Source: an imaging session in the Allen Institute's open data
# A resting visual cortex pauses when a picture vanishes, and other neurons fill the wait

For much of this session, the visual cortex of a resting mouse pulsed in time with a flashing pattern. Activity rose while the pattern was on and dropped when it went off, at every depth and in two cortical areas. This looks like a plain series of visual responses, but two observations complicate it. When the mouse roused itself, the pulsing all but disappeared, although the screen kept flashing and the neurons kept reporting what was on it. And when a steadily repeated pattern failed to appear, the resting cortex produced the next pulse anyway, at full size, carried by different neurons.

Two processes seem to account for this. The end of a stimulus sends the resting network into a brief shared pause. Then a large population that the stimulus had apparently held down begins to climb, for about a second or longer unless the stimulus returns. Together they can look like a cortex anticipating a beat. Neither process needs a beat, which favours a cortex recovering from the last thing it saw. But the climb is fastest when one pattern repeats steadily, so a role for expectation remains open.

## The circuit and the experiment

The primary visual cortex (V1) receives signals from the eye by way of the thalamus, chiefly in its middle layer. It exchanges dense connections with its neighbour, the lateromedial area (LM). Both areas also receive acetylcholine and noradrenaline, whose activity rises with pupil size (Reimer and colleagues, 2016, Nature Communications). The pupil therefore gives an outside view of the state the circuit is in.

The mouse was a four-month-old male in the Allen Institute's OpenScope programme. Its neurons, excitatory and inhibitory alike, carried the calcium indicator jGCaMP8s, concentrated in the cell body. A two-photon microscope followed 1,194 neurons in V1 and 901 in LM for 73 minutes, at about 9.5 frames per second. Each area was sampled near 60, 200, 325 and 425 µm deep, roughly from the top of layer 2 to upper layer 5. Activity is given as percentage change in fluorescence (ΔF/F). Differences are in percentage points, with standard errors across trials.

The mouse had no task and was free to run on a disc. In the main block, lasting 27 minutes, one drifting striped pattern (a grating) appeared for 0.37 s, followed by 0.33 s of grey, more than 2,200 times. Occasionally it came early, came late or was left out. Mixed blocks before and after kept the same beat, also with occasional omissions, but varied the drift among 14 directions. Later blocks showed gratings back to back, and the main block's grating at irregular intervals.

The mouse ran on and off for the first quarter of an hour and then mostly rested, with sudden rousings. It spent 52% of the main block quiet, meaning still with a small pupil. For 33% it was aroused, meaning that its pupil was at least 23% wider than the usual quiet size, whether or not it ran.

## The end of a grating makes the quiet network pause

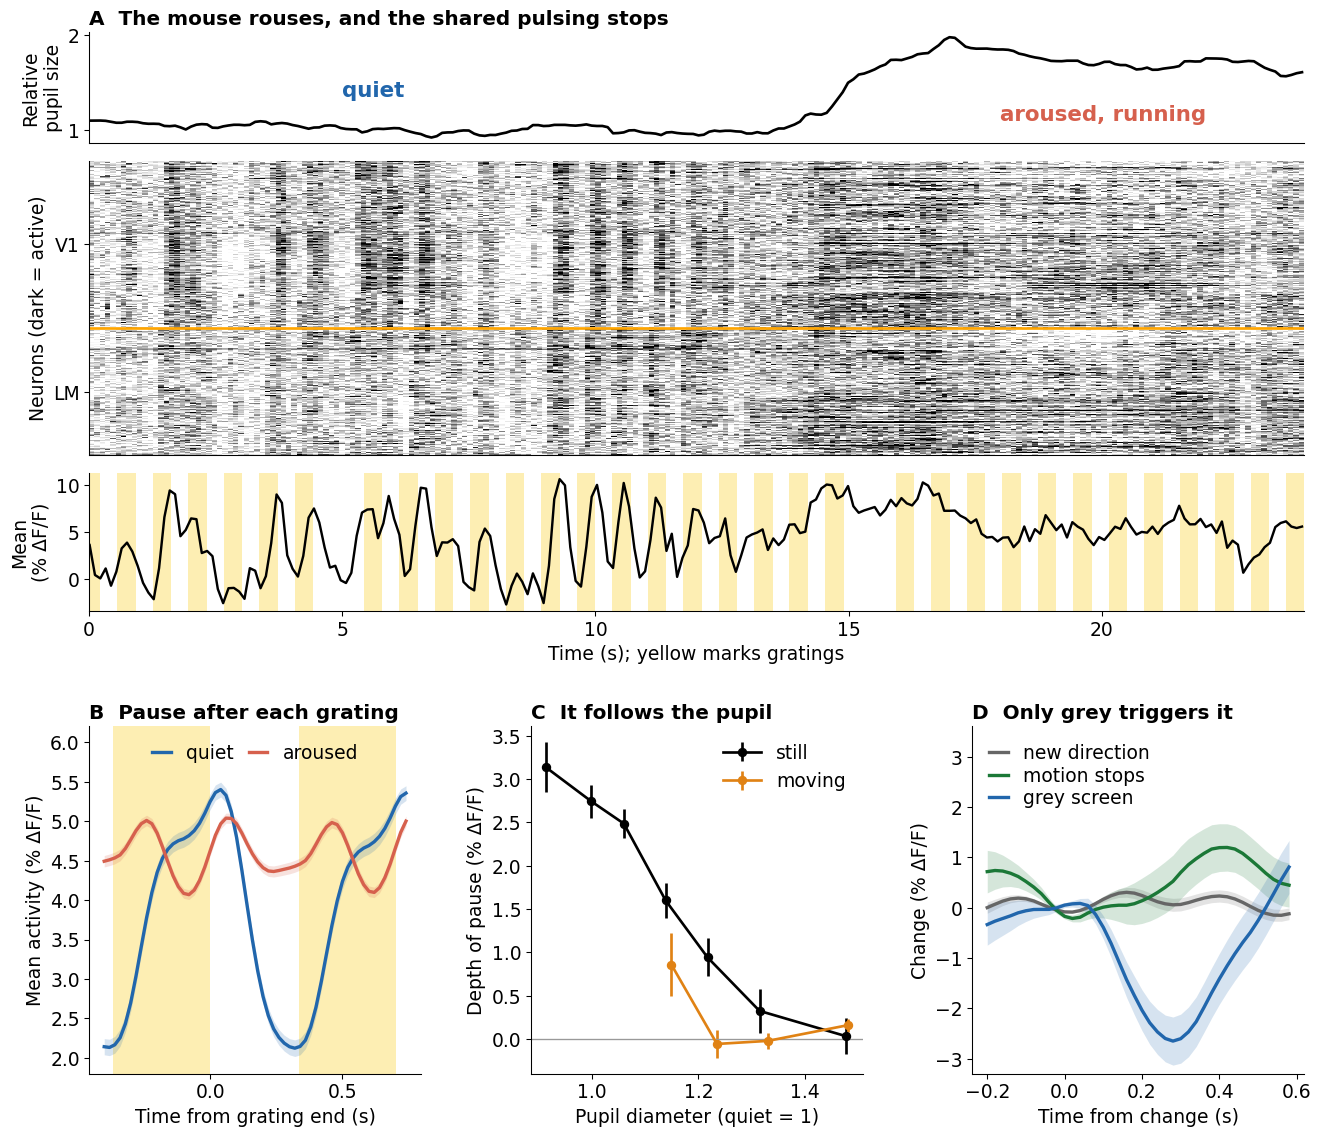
In the quiet mouse, mean activity fell from 5.1% to 2.4% within about a third of a second of a grating's end (panel B; yellow marks gratings in all figures). The fall was significant in 65% of neurons. It reached its halfway point after 0.14 to 0.16 s at all eight imaging sites, so no layer or area detectably led. It was deepest in V1 at 330 µm, near the thalamic input layer, where it measured 5.6 points.

Fading visual responses explain only part of this. The neurons clearly driven by the grating supplied 38% of the drop, and the rest came from the remaining cells. When the screen stayed grey for longer, activity recovered without any new stimulus, by 1.4 ± 0.4 points within a second even in the irregular block. Nor was the drop just background glow from surrounding fibres. It remained in 51% of neurons with that background subtracted in full.

The back-to-back gratings identify the trigger (panel D). A switch to grey lowered activity by 2.2 ± 0.4 points. A switch to a new direction did not lower it, and neither did a halt in the motion. The network paused when contrast was withdrawn, and this needed no rhythm of flashes.

A plausible mechanism, untested here, is a brief collapse of the mutual excitation that keeps cortical neurons active. Other work shows that drowsy cortex falls into short shared silences, which inhibition of the thalamus can induce locally (Lewis and colleagues, 2015, eLife). Visual stimuli can also set off slow voltage oscillations that make mouse V1 less responsive (Einstein and colleagues, 2017, Journal of Neuroscience). The pause may be a relative of these events. Calcium signals cannot show whether the cells fell completely silent, or whether thalamus or cortex gave way first.

## Arousal largely removes the pause

In the aroused mouse the same grating ended with a fall of only 0.1 points, and just a ripple of about one point remained in each cycle. Individual neurons still followed the stimulus, but they went in opposite directions: 25% fell and 31% rose, so their sum barely moved. The average correlation between pairs of neurons dropped threefold, from 0.043 to 0.014. Panel A above shows one rousing, in which the shared pulses die away within a few flashes.

Running was not required. With the mouse standing still, the pause shrank steadily as the pupil widened, from 3.1 points at the smallest pupils to nothing at the largest (panel C). Elapsed time does not explain it either. In the last five and a half minutes of the main block, the fall was 2.9 ± 0.2 points in quiet moments and absent in aroused ones. The abolition was less complete in the mixed and irregular blocks, where the aroused cortex still dropped by 0.7 to 1.3 points.

Acetylcholine and noradrenaline probably keep thalamus and cortex excitable enough to ride through the loss of input, although neither was measured. On this reading, much of the quiet cortex's pulse is a recovery from the preceding dip. Indeed, averaged over all sites, activity at the end of a grating was similar in the two states, 5.1% against 4.6%. The large difference lay between gratings.

## When the grating fails to come, other neurons take its place

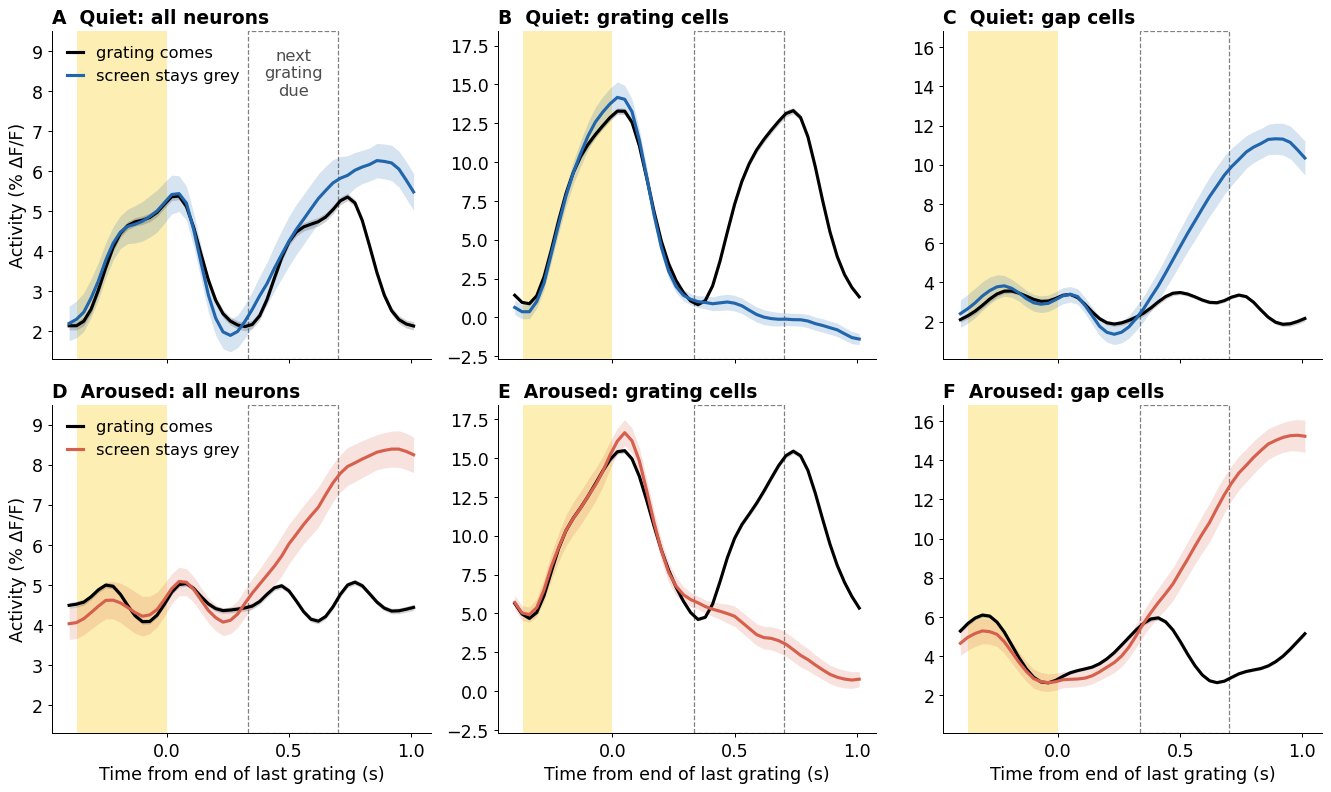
On 68 occasions in the main block the screen stayed grey for a second or more, because a grating was late or omitted. In the quiet mouse, the population then rose by 2.9 ± 0.6 points at the time the response would have come. A real grating raised it by 2.3 ± 0.1 (panel A). Total activity was almost useless for telling whether anything had been shown. This match was particular to the main block. Among mixed gratings, a gap raised the quiet population by only 1.2 ± 0.6 points, against 3.7 ± 0.2 for a grating.

In the main block, the identity of the active neurons told the two cases apart. Their pattern revealed 95% of the missing gratings on held-out trials, with 0.2% false alarms. One group, here called grating cells, made up 12% of neurons and was more active when the grating came. These cells produced no echo of the absent stimulus and simply continued to decline (panels B and E). A much larger group, the gap cells, rose when the screen stayed grey (panels C and F). In the aroused mouse they made the blank screen more effective than the grating: mean activity reached 7.0% without it and 4.6% with it.

Gap cells made up 44% of all neurons, 51% in V1 and 35% in LM. Some of that count may be signal shared with neighbouring cells and fibres. Full background subtraction leaves 26%, with the highest share, 38%, in V1 at 330 µm. Sham gaps placed among ordinary trials yielded no such cells. The rise occurred whether the mouse was moving or still, and long gaps caused no reliable change in running or pupil size.

Gap cells were ordinary visual neurons. In the first mixed block 60% of them were tuned for orientation or direction, about the same as in the whole population. Among cells preferring stripes at right angles to the repeated grating, 60% were gap cells, against 23% of those preferring its orientation. Part of that contrast is inevitable, since a cell strongly driven by the grating can hardly qualify.

The simplest account is that a full-screen grating excites a minority of neurons and, through inhibition, restrains many more. The grey screen releases them. Inhibitory neurons containing the peptide VIP are known to ramp up when familiar images are omitted (Garrett and colleagues, 2020, eLife). They are far too rare to make up a quarter of the population, so most gap cells are presumably excitatory. VIP cells could assist them by suppressing other inhibitory neurons, but that is a guess.

## Gap cells climb without a beat, but fastest when one grating repeats steadily

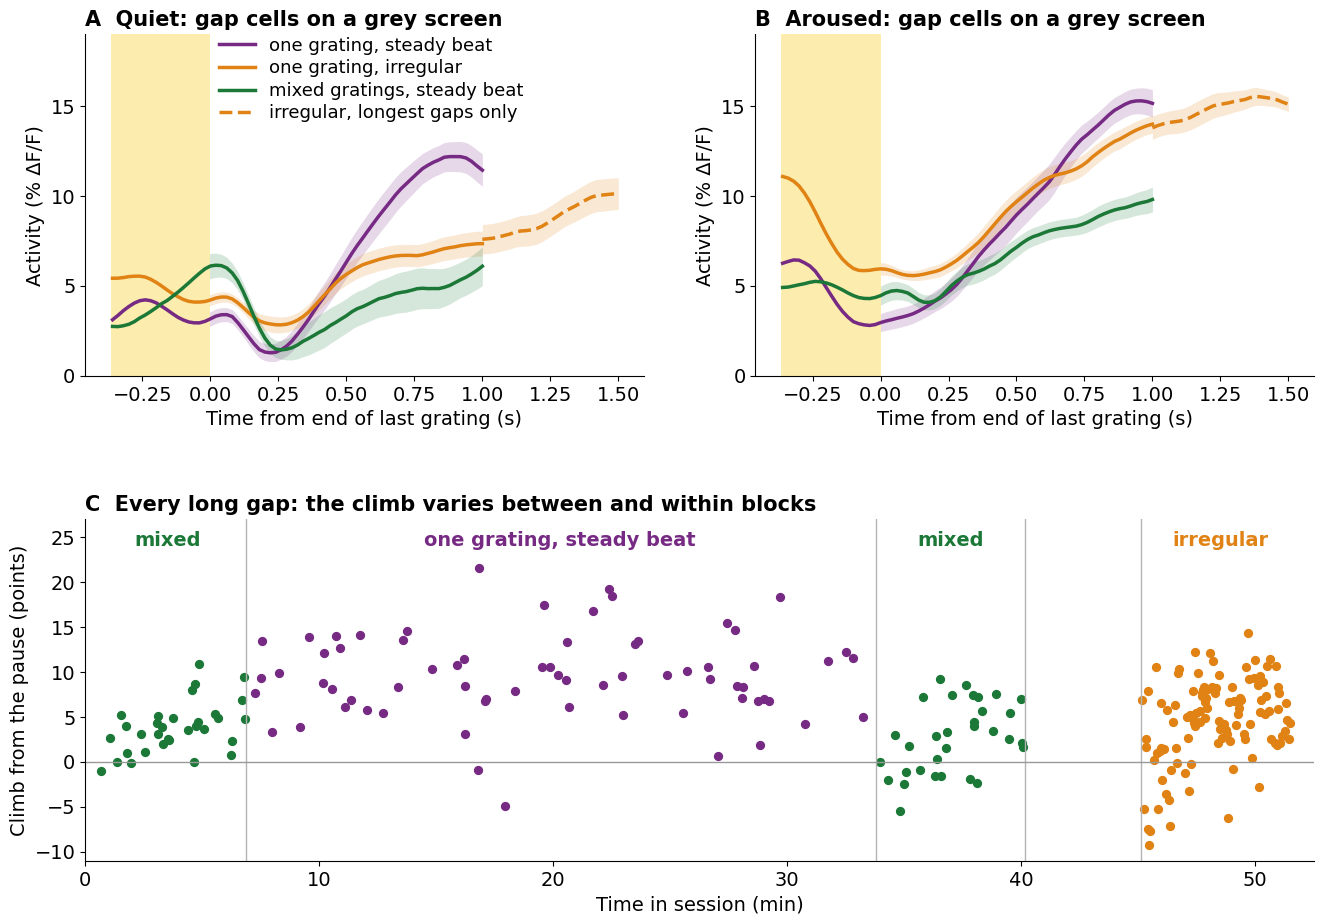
A neuron that signals a broken expectation should wait until the expected moment has passed. Gap cells did not wait. In the aroused mouse they began climbing before the next grating was due, in ordinary cycles too, and the grating cut them short. A long gap let the same climb continue, until it levelled off near 0.9 s.

The climb was also present in the irregular block, where there was no fixed moment to expect. Largely the same neurons took part, with a correlation of 0.79 between their rises in the two blocks. The 224 strongest gap cells made half of their first second's climb by a median of 0.54 s after the grating ended in the main block, and 0.48 s in the irregular one. Most did so between 0.42 and 0.66 s, in a loosely repeatable order (rank correlation 0.3 to 0.4 between separate sets of trials). They formed overlapping ramps, with no sign of a relay of brief bursts. Electrical recordings from mice performing a task likewise found that visual cortex ramps straight through an omission (Nitzan and Buzsáki, 2025, Science Advances).

One result resists the simplest version of this account: how far the cells climbed within a second depended on context. In the quiet mouse, gap cells rose from the bottom of the pause by 9.1 ± 0.8 points with one grating on a steady beat. They rose by 3.8 ± 0.6 with the same grating at irregular intervals, and by 2.8 ± 0.8 with mixed gratings on the steady beat (panel A). Over the same interval in the aroused mouse the values were 8.7, 6.2 and 4.1 (panel B), although in the irregular block the cells started higher and ended at nearly the main block's level. The average over all neurons also rose two to three times as much in the main block, so the choice of cells does not explain the difference. Given 1.5 s, gap cells in the irregular block largely caught up, reaching 10% when quiet and 15% when aroused, against main-block peaks of 12% and 15%.

This enhancement needed no long training. The first ten long gaps, all within four minutes of the main block's start, averaged 9.0 points, and the last ten 8.5. The climb shrank again when mixed gratings returned (panel C). But it also changed while the stimulus rules stayed the same. It doubled during the first mixed block, from 2.5 to 5.2 points, and in quiet moments of the irregular block it went from 1.5 before a rousing to 5.9 afterwards. Slow changes of state may therefore contribute to the differences between blocks.

A steady beat alone was not enough. The fastest climb followed dense repetition of a single pattern. Repeatedly inhibiting the same neurons may build up a rebound over some seconds, whereas mixed gratings spread the inhibition around and irregular ones allow more recovery. However, one short preceding interval did not enlarge the climb in the irregular block, so any such build-up would have to span several flashes. A quickly formed expectation of that particular grating also fits. This session cannot separate the two, particularly as the irregular block came only once, and later.

## Mistimed gratings draw little reaction

The gratings that actually broke the rhythm were treated much like any other, once activity left over from the gap had had about 0.2 s to fade. No neuron responded detectably differently when the gap was shortened to 0.13 s or stretched to 0.48 s, though 35 trials of each would miss small effects. After a one-second gap, 14 of the 2,095 neurons were less active than usual and eight were more active. All eight were gap cells, probably still elevated from the wait. For each kind of mistiming, the population mean came within half a point of normal.

There was one possible exception. LM's grating cells reached 3.1 ± 0.9 points higher for an early grating. About 1.3 points of that is expected from the lingering previous response, and the remainder is too uncertain to call a timing signal.

A change of content did stir LM, though it happened only once. When mixed directions returned after 27 minutes, the first five gratings lifted LM's mean activity from 4.2% to 7.9%, a level reached in fewer than 1% of comparable quiet stretches. It then settled near 5.3%. The pupil did not widen, and V1 stayed within its ordinary swings. Fresh directions may have reached neurons and synapses that had been little used for the whole block.

## Arousal shifts activity towards the deep layers

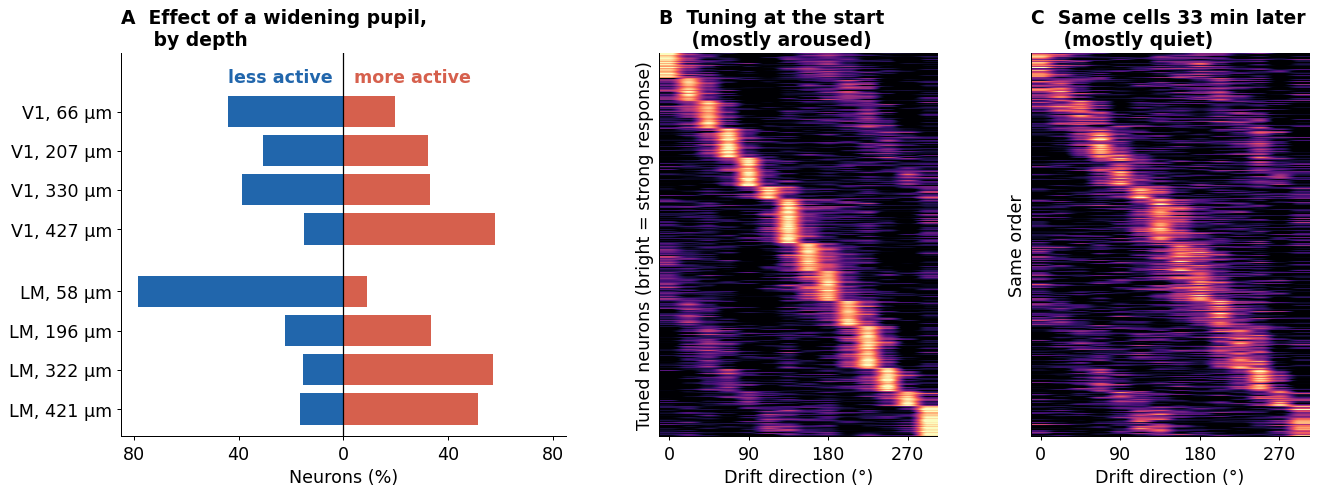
Arousal also changed which depths were active (panel A). In the deepest V1 sample, 58% of neurons became more active as the pupil widened and 15% became less active. The two deep LM samples behaved similarly, with 57% and 51% increasing, whereas V1 at 330 µm was about evenly split. The three increasing sites rose at every one of 14 large, abrupt rousings. LM at 322 µm averaged 4.9% in the quiet mouse, 8.2% when it was aroused but still, and 8.4% when it was moving. Locomotion itself thus added little there.

The top of LM went the other way. During the main block, 78% of its neurons became less active with a wider pupil and only 9% became more active. This result is less secure. The background near the surface dimmed by almost 1% at rousings, perhaps because widening blood vessels absorbed light. With the background fully subtracted, shallow LM still leaned towards suppression, 42% against 13%, but a weaker suppression in shallow V1 disappeared. The shallow LM decrease was also inconsistent across rousings in other parts of the session.

The deep increase survived background subtraction. If these sites lie in or near layer 5, which depth alone cannot establish, arousal favours a layer that sends signals out of the cortex. Arousal-driven inhibition from layer 1 could explain the shallow decrease in LM, but the cell types were not identified.

## Preferences survive both repetition and rest

Beneath these swings, the neurons kept their preferences (panels B and C). In the first mixed block 1,294 neurons, 62% of the total, were tuned for orientation or direction. Thirty-three minutes later, 76% of them preferred an orientation within 22.5° of the original, against 37% by chance. Tuning curves were most repeatable at the middle depths of LM, with median correlations of 0.81 and 0.83, compared with 0.49 to 0.69 across V1. Tuned signals reached half strength 0.12 to 0.21 s after a grating appeared at every site, too close together at this frame rate to reveal an order.

With each block's average activity set aside, the population patterns of the first mixed block, when the mouse was mostly aroused, identified which of the 14 directions was shown on 98% of trials in the second. Accuracy was 98% on quiet trials and 99% on aroused ones. V1 alone gave 87% and LM, with fewer neurons, 98%, both far above the chance level of 7%.

The cells that preferred the repeated grating were about 15% less active under repetition than when it came among other directions, but more than 2,200 flashes did not wear them out. In aroused periods they responded with 6.9 points early in the main block and 8.8 late in it. In the mixed block afterwards, their selective response was 78% of its original size, within the range of 60% to 121% seen for cells preferring other directions.

These preferences probably rest on stable wiring, while state and recent history set the activity on which they ride. The shared pause moves many neurons together and leaves the differences between them readable.

## How far this reaches

These are measurements from one passive mouse on one day. Its quiet state may have included drowsiness, but no brain-wave recording was available to tell. The V1 and LM samples viewed parts of the screen about 30 to 40° apart, and each depth was sampled once, so differences between sites need not hold generally. Within those limits, the session shows that a cortex can produce a full-sized wave of activity about when a repeated stimulus is due, with nothing on the screen, while the neurons that represent the missing stimulus take no part in it.

